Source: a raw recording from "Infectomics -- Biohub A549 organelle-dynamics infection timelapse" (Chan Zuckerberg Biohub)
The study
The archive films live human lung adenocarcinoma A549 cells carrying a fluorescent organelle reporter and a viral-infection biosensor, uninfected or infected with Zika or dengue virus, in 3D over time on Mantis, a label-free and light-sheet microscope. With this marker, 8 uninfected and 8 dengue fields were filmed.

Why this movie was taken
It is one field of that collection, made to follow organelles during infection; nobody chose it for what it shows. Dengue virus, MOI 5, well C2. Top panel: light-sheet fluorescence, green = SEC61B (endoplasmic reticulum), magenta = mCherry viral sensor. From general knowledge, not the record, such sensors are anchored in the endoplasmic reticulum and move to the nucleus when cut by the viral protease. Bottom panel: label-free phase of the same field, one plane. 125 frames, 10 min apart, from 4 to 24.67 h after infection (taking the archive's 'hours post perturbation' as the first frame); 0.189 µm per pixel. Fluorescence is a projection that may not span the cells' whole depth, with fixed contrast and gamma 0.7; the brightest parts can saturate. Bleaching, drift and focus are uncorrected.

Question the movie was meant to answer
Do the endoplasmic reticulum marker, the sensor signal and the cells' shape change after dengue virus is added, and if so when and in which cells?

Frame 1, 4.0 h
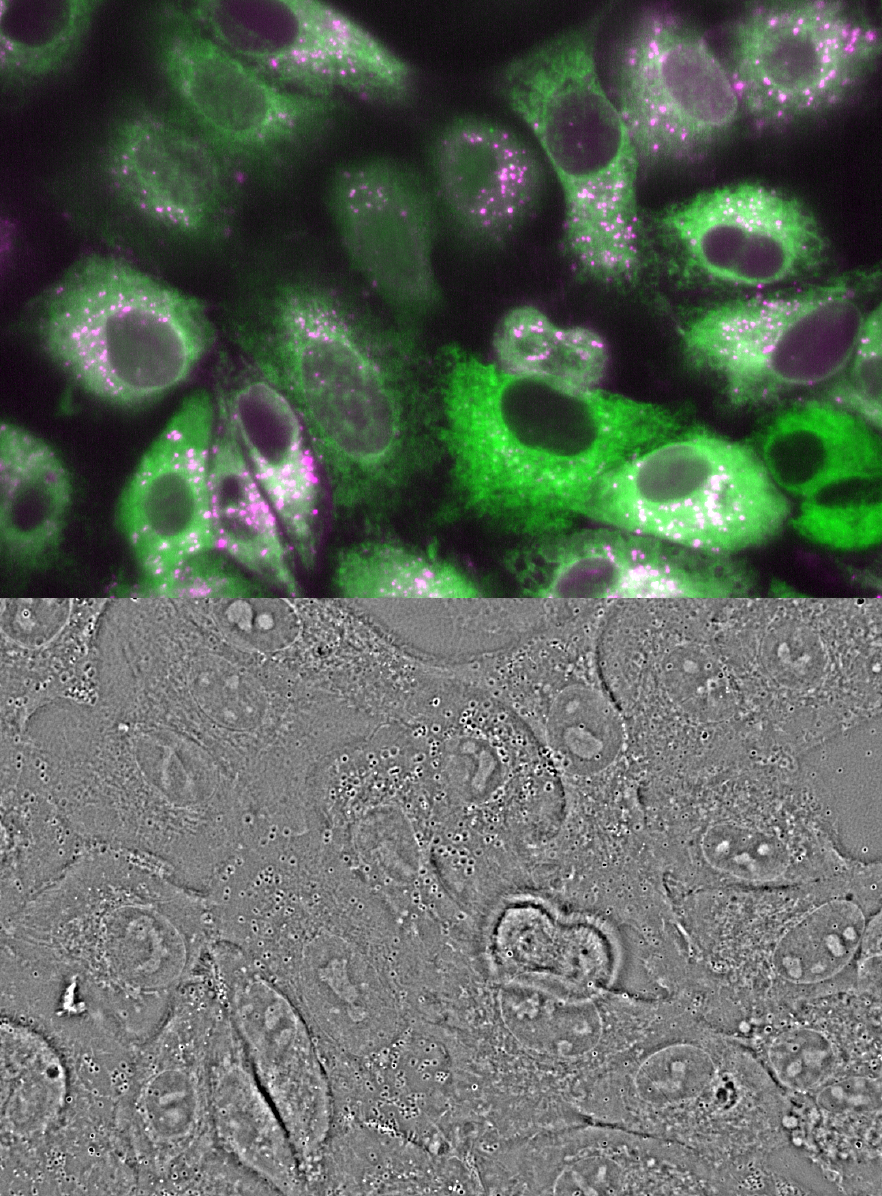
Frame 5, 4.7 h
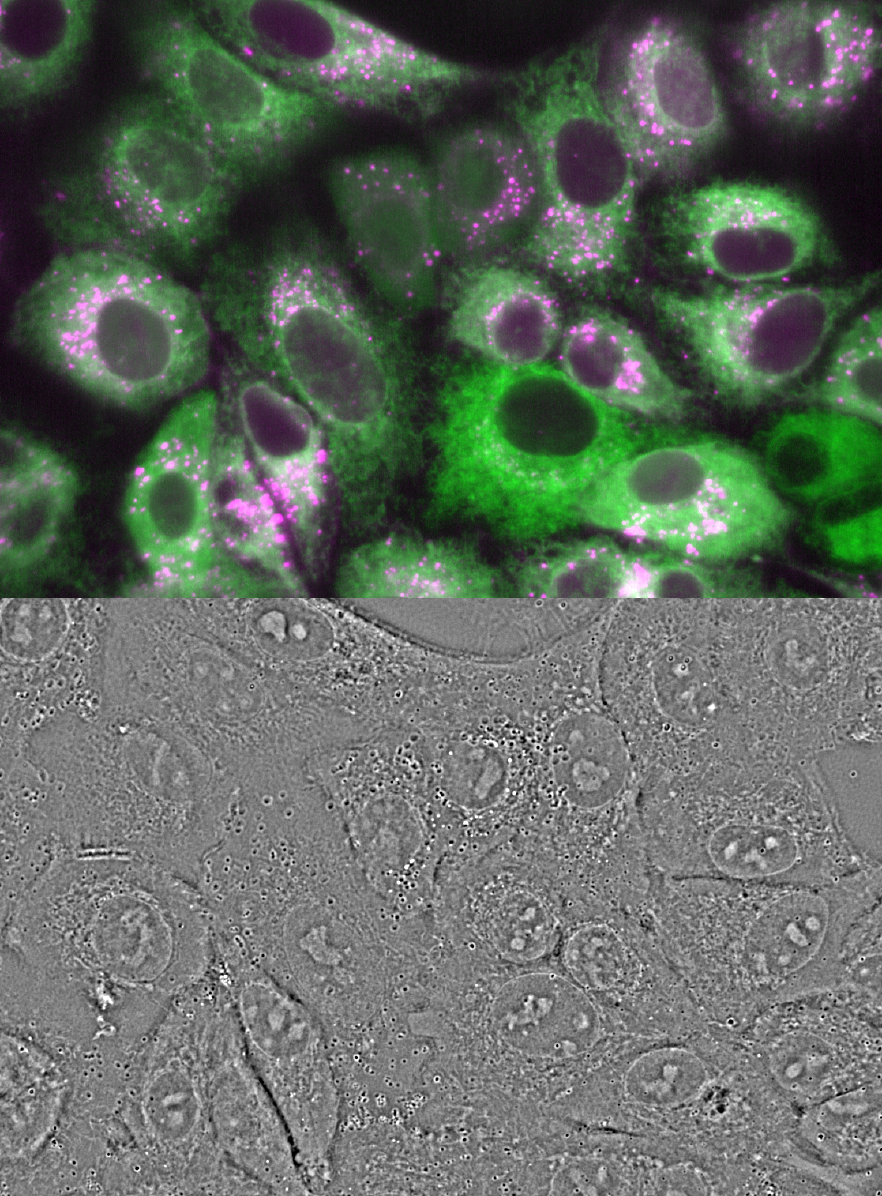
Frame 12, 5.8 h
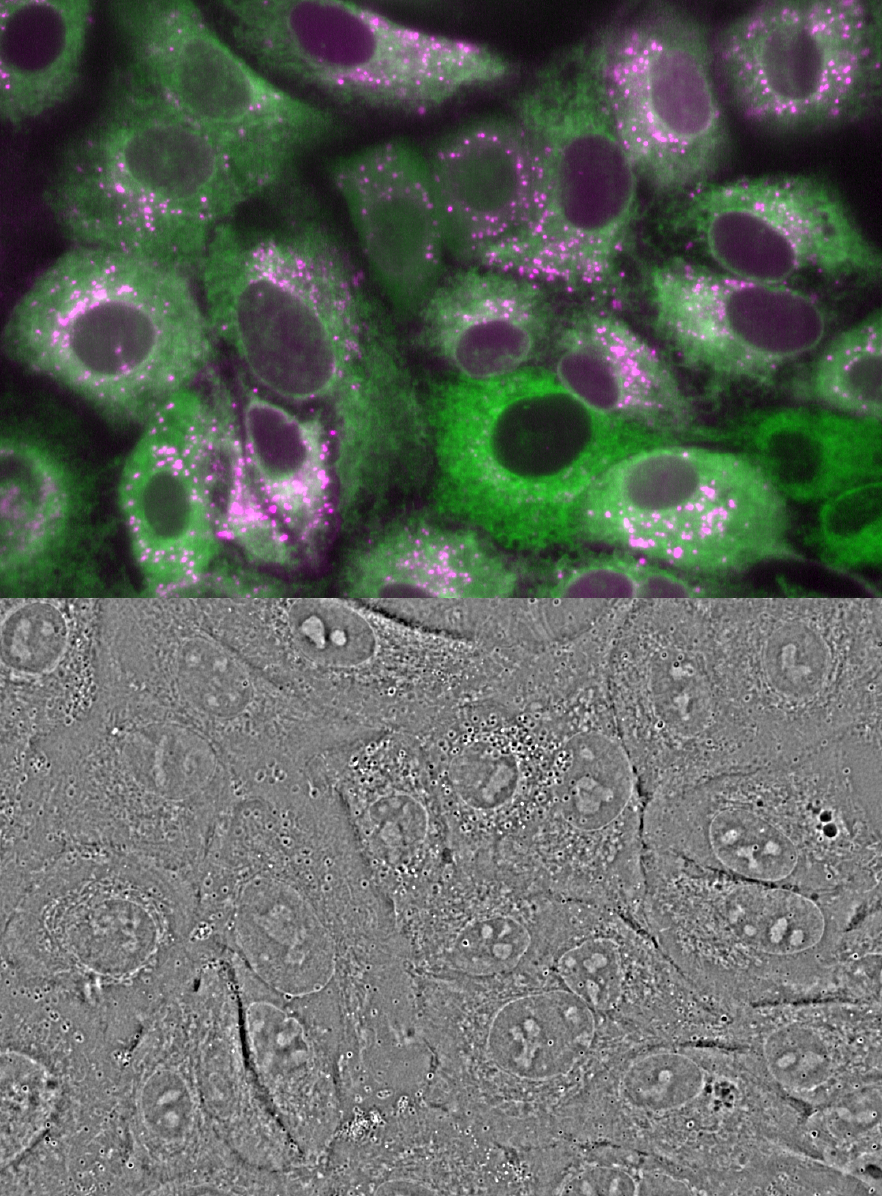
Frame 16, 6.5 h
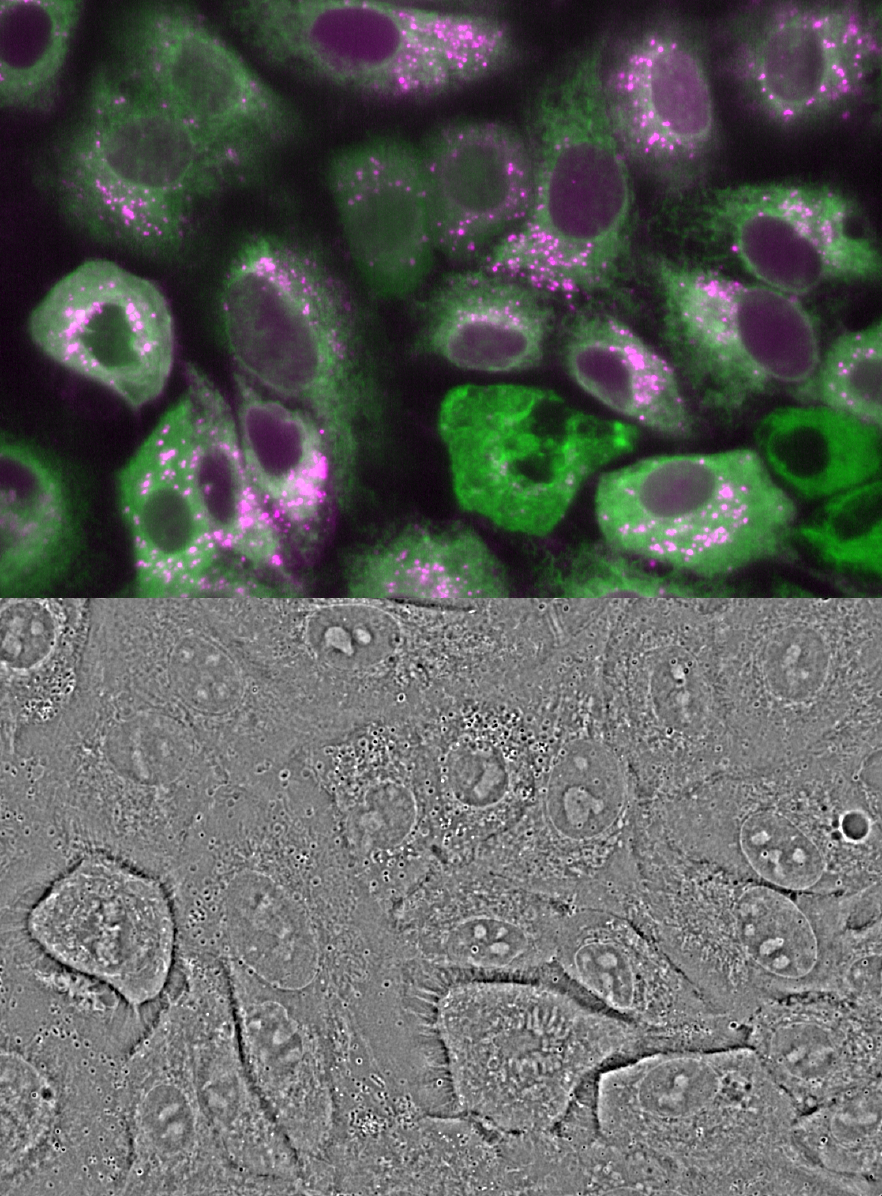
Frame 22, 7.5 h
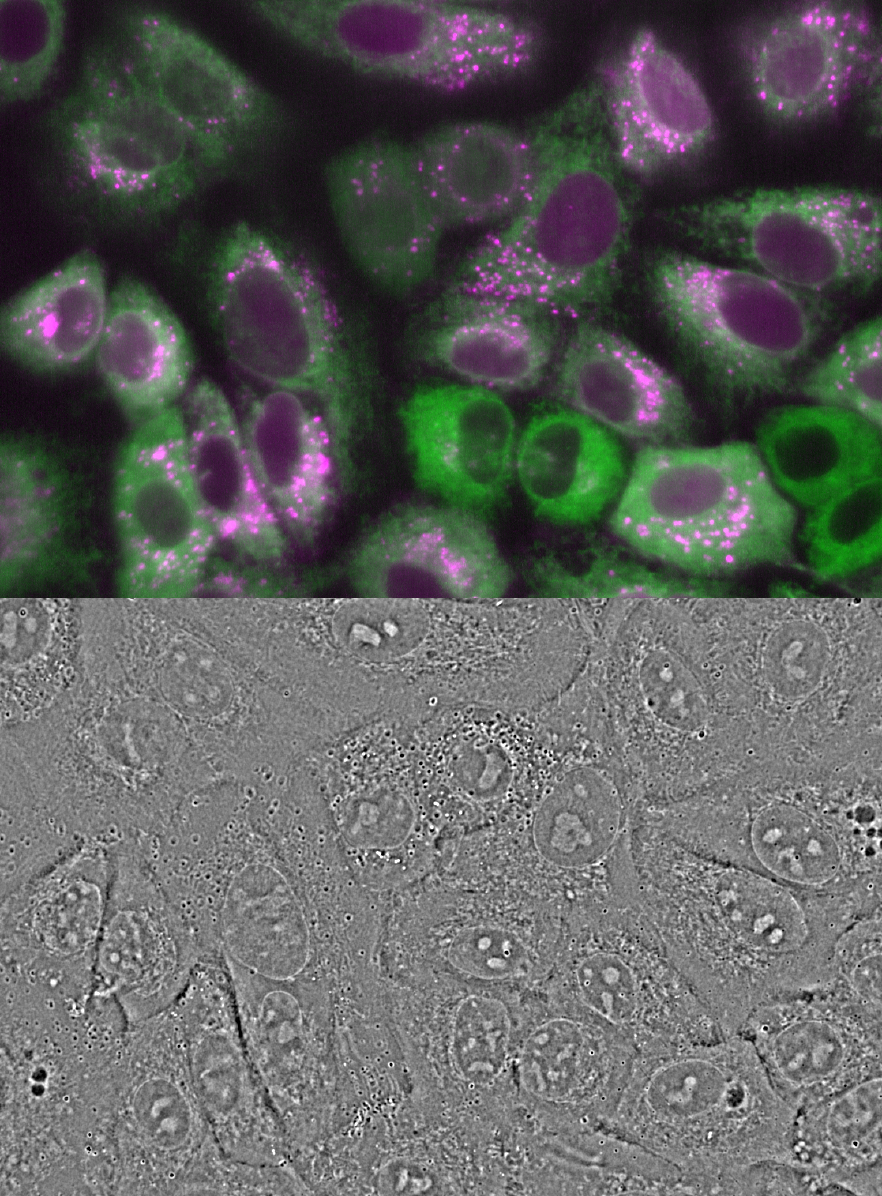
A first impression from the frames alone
Sisters with similar puncta at birth split into a sensor responder and a long-lived non-responder. Seen: both daughters inherit puncta and similar faint nuclear haze. One fills its nucleus after about 13 h. The other keeps a dark nucleus and survives to 24.7 h, while several neighbouring cells die. Known: cells infected at one multiplicity vary strongly in virus load. Inference: the incoming virus or replicating RNA may have been split unequally at division, one sister may have been infected after birth, or one may have mounted an effective antiviral state. Shared lineage and neighbourhood reduce reporter expression as an explanation.

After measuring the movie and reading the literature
Dengue-exposed sister cells diverge in infection sensor response
In one of four sister pairs scored after dengue virus was added, one sister switched on a working infection sensor at about 14.5 hours while the other still looked like an uninfected cell when filming ended at 24.7 hours; why is untested.

Not tested first: the movies carry no marker of viral RNA, viral protein or interferon, and sister onsets were not compared with unrelated cells. The cause is therefore open.

What is seen is one pair. The movie opens on a cell completing division about 4 h after dengue virus was added. Its daughters separate in the next frame and remain neighbours throughout. The left nucleus fills with sensor, crossing 1.5 times its minimum at 14.5 h and reaching about three times it. The right nucleus never fills in 20.7 h of life: its nuclear-to-cytoplasm ratio ends at 0.54 against 3.27, close to uninfected cells (median 0.66 at 30 hand-picked points, some misplaced). Sensor is still visible in its cytoplasm.

Several measurements cut against the first reading. The daughters were not born with similar puncta; the non-responder had roughly 1.5 to 2.7 times more, with saturation. They were not alike until 13 h either: the right nucleus is already dimmer at about 7 h, partly because its whole sensor level is lower. Survival does not separate them, since both live to the end. SEC61B gives mixed evidence: lower in the non-responder at frames 24-50 and higher from frame 60 on.

The count is small. Of four scored sister pairs, all from one well, this split to the end occurs in one. A second pair, in another field, splits only in timing, by 3.3 or 5.2 h depending on the threshold; its later sister does respond. In the other two, both sisters respond. Another nucleus stays dark at the top left, but may share a cell with its filled neighbour. Unscorable pairs were left out. No rate follows, nor whether sisters are more alike than strangers.

Projection adds cytoplasmic light over nuclei and may miss depth, but it cannot easily fill one of two adjacent nuclei threefold. The end of filming matters more: 'never' means 'not by 24.7 h'.

The simplest account is chance in establishing infection. A slow responder or a poorly reporting sensor remains possible. Unequal sharing of virus at division fits the early birth but has no direct support.

Heterogeneous dengue infection of single A549 cells is known (PMC4697809), and a comparable sensor enters nuclei from about 8 h in U2OS cells (PMC9640912). I found no sister comparison in flavivirus infection, searching titles and abstracts only. What remains new is this single pair; many pairs, with endpoint viral RNA and NS3 staining, would be the test.

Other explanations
1. Merely slow: the lagging sister of the second pair filled 3.3-5.2 h late. Focal lag exceeds 10 h with no upward trend, but the film ends at 24.7 h. About 20%. 
2. Sensor cannot report in that cell (cut-resistant, or magenta held in lysosome-like puncta, more abundant in this sister; its diffuse sensor is also lower). Total absence is rejected by the persistent ring; reduced sensitivity is not. About 12%. 
3. Track swap: not seen in the frames inspected; not every frame was viewed; <2%. 
4. Bleaching, focus, projection: whole-depth coverage is not guaranteed and the projection adds cytoplasmic light over nuclei, which explains part of the early haze. It would brighten a dark nucleus rather than darken it and cannot triple one adjacent nucleus only. Fixed contrast, gamma (inverted) and saturation affect puncta amounts. <3% for the fate split. 
5. Death of a neighbour: the bright responder next to it dies near 20.7 h, after the split; rejected. 
6. Inherited puncta set fate: the puncta-rich sister is the non-responder in the focal pair, but the sister with visibly more puncta responds first in field_C_2_000000 (by eye); no common direction in 2 pairs.

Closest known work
NEAREST: PMC4697809 (opened, passages): live reporter dengue in IFN-competent A549 cells; infection and interferon-reporter responses highly heterogeneous and stochastic; protected cells mostly stay virus-negative. Same cell type and virus; the passages read do not compare sisters. What is left as new: a single followed sister pair with opposite sensor outcomes. 
PMC9640912 (opened, passages): ER-anchored protease-cut sensor in dengue-infected U2OS; nuclear entry from about 8 h, half-maximum about 14 h, mock negative; reports ER-signal increase; no lineage analysis in passages read. 
PMC5826272 (opened, passages): very wide range of dengue RNA per Huh7 cell; no clear early cell-cycle effect; endpoint, no lineages. 
PMC6039982 (opened, passages): A549 sisters tend to die in the same way after a toxin; no virus. 
PMC3265471 (opened, passages): stochastic interferon-beta induction; no live sister tracking in passages read. 
PMC8402812 (not opened): review of infection variability. 
Searches for uneven virus inheritance at division returned no direct match.

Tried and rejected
Track swap, absent sensor and field-wide bleaching do not explain the split. Puncta inheritance as predictor: opposite direction in two pairs. SEC61B retention as independent evidence of non-infection: weakened, since the order of the sisters reverses between frames 50 and 60. Survival as a difference: dropped, both live. The tracker drifted on S4a and several non-sister cells, so no field-wide onset distribution is reported; S4a first scored as non-responding because of drift and was redone with waypoints, where it fills. S4b gave 11.0 h by ratio and 12.17 h by the minimum threshold. Not scored: daughters of the SEC61B-bright cell (too little sensor), a bottom-edge pair, a pair dividing after responding, and edge or diffuse-sensor pairs in field_C_2_000000; leaving these out could bias the 1 of 4.

